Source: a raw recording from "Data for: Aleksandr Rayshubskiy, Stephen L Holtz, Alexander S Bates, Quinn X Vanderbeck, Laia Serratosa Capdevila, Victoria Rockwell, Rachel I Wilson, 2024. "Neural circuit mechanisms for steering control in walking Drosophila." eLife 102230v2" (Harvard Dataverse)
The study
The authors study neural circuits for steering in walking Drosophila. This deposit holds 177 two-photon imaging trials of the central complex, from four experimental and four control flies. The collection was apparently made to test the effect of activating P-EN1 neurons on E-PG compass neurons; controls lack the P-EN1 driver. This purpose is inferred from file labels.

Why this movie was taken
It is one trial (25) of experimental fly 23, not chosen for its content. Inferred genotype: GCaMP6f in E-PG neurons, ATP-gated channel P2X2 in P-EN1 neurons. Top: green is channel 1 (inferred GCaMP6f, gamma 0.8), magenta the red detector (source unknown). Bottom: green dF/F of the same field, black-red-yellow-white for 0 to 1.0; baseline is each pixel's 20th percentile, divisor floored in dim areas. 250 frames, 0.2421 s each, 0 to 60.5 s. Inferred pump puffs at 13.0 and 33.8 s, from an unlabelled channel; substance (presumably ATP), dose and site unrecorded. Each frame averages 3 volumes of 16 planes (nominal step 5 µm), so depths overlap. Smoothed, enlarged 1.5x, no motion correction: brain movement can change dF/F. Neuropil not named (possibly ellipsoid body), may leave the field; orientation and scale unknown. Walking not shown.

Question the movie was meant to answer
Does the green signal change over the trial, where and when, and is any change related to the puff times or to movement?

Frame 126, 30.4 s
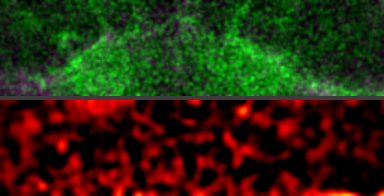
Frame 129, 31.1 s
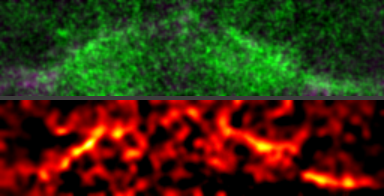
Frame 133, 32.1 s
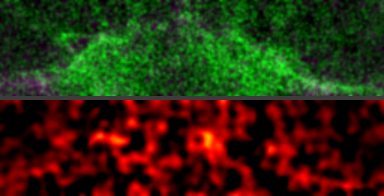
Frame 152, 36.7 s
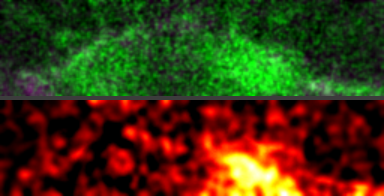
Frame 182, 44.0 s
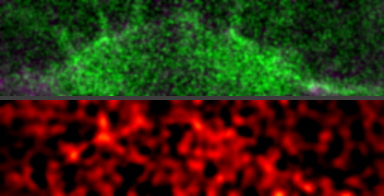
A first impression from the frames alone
A sector-like E-PG bump ignites after a quiet gap, sags, rallies and fades without visible travel. Frames: the lobe is near baseline at 36.2 s, strongly active by 36.7 s, weaker at 37.9 s, strong again at 39.6 s, reduced at 41.3 s and nearly quiet at 43.0 s. Raw GCaMP6f brightens too. This is the trial's largest and longest event, starting about 2.6 s after the second puff. Established: ring attractor networks can sustain a bump through recurrent excitation, and GCaMP6f decay is much shorter than this event. Inference: the rise could be a displaced bump returning, a jump to a new heading, a turn, or a walking-related gain change; the rally implies renewed drive.

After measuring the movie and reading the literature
Silent compass sector lights after drug puff
In one fly, after one of two drug puffs, a small patch of compass-neuron activity lit for about two seconds and then a sector often active in this fly's other trials lit for about six seconds, but one such event cannot show that the puff restarted it.

The tests that would settle this, ball rotation and a view of the whole ring, are unavailable, and the count is against a strong claim: of five puffs in fly 23 given when the right lobe was silent, one was followed by clear ignition.

The event itself is real. In trial 25 the right lobe of the imaged E-PG neuropil goes from +0.04 to +0.59 in two frames (36.07 to 36.56 s) and stays mostly above 0.2 for 5.8 s. The opposite lobe and red channel do not follow, in-plane shift is under a pixel at onset, and the event survives removal of focus proxies. The patch stays in place. The rally is two frames, marginal, and follows a brain movement.

The gap was not simply quiet. Just after the puff a patch at the lower centre rises to about +1.2 and is gone by 36.07 s; the right lobe starts one frame later. Puff 1 lit the centre patch alone. In trial 19 of this fly, at all five usable puffs the right lobe was on before, went off, and the centre region lit; the right lobe was back within 4 s after four. Its map there matches trial 25 (r=0.93), but the centre maps match poorly (r=0.17), so a shared jump site across trials is less secure. In trial 22 no clear return followed four puffs. Trial 24, unpuffed, shows nothing, and in a control fly four isolated puffs changed the pattern no more than random times (p=0.77).

The source paper reports that PEN1 stimulation makes the bump jump, usually to one place, and that a turn returns it in 40% of trials. It discards trials with faded bumps. What is left as new is only that the later sector was silent beforehand, in one event.

I favour a linked sequence, evoked patch then re-formation, at about 55%. Against it: right-lobe onsets from silence also occurred three times outside post-puff windows in 137 s, against three inside in 12.8 s, of which one was field-wide; and latency in trial 19 was no shorter than chance. Spontaneous restart is about 35%. Cause and mechanism are untested; stored heading is speculation (8%).

Processing: each frame averages three volumes of sixteen planes, so depths overlap, a jump faster than 0.24 s looks instantaneous, and a bump in the part of the ring cut off below the field would look like silence. Averaging could therefore create the apparent gap and lack of travel, and the crop could create the apparent silence; it would not create the one-sided brightening. The per-pixel baseline was bypassed by using raw green.

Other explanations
1) Spontaneous re-ignition, for example on resumed walking, coincident with the puff (about 35%). For: 3 right-lobe onsets outside post-puff windows, one in mostly quiet trial22 at 51.8 s; 1 of 5 silent-start puffs. Against: 0 such onsets outside windows in trials 24 and 25; onset one frame after the centre patch ended. A random time falls within 3 s after one of two puffs about 10% of the time (inference).

2) One bump travelling below the field or faster than a 0.24 s frame. Not excluded, and compatible with the best explanation or with rival 1. No intermediate peak inside the field at 35.8-36.1 s.

3) Direct delayed ATP effect on the lobe (under 5%). In 5 of 5 trial19 puffs the lobe goes OFF, and main puff 1 did not light it.

4) Axial shift, motion or processing artefact: about 3% for the event, which survives proxy regression; about 35% for the rally. The lateral tract is modestly brighter (0.21 against 0.06, quiet SD 0.12), so some focus shift may ride on the event.

5) A turn to a new heading: untestable without ball data.

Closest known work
Nearest opened: PMC12279373, the source (passages). Same: PEN1 stimulation, jump to a stereotyped place, later activity at another place. Left as new: only that the later sector was silent beforehand, seen once.

PMC5440168 (opened, passages): bump amplitude varies with angular velocity and drops when P-EN output is blocked; persistence modelled as an E-PG/P-EN loop. Differs: no puff-then-ignition sequence in the passages read.

PMC10881393 (opened, passages): standing flies are slower or less likely to reach the goal heading on FC2 stimulation. Different cells, related state dependence.

PMC10881397 (opened, passages): ATP/P2X2 on PFL2 cells in the bridge. Different cells; no such sequence in the passages read.

PMC8425968, PMC5529380 (abstracts only): bump-stabilising circuits and models.

Green et al. 2019 (cited by the source for the original PEN1 result): not found in the searches, not read. Seelig and Jayaraman 2015: could not be opened; that it describes bump decay or persistence in standing flies is memory, an unchecked lead.

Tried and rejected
Rejected as cause of the event: in-plane motion, focus proxies, global gain (left lobe flat), saturation, a brighter static right-lobe bump hidden by the baseline.

Came out against or null: latency in trial19 no shorter than shifted times; silent-start ignition 1 of 5 and spontaneous onsets present; rally marginal; the centre map of main puff 2 correlates only 0.17 with trial19's mean centre map, and 0.66 between the two main puffs, so "same jump place" across trials rests on the shared region of interest, not the map.

Positive controls: the trial19 right-lobe drop at puffs is found (0.76, p=0.003), as is its pattern change (p=0.003), with the caveat that the authors timed puffs by eye for large jumps. Control fly: p=0.77.

Cannot be run: ball alignment, whole ring, single planes.

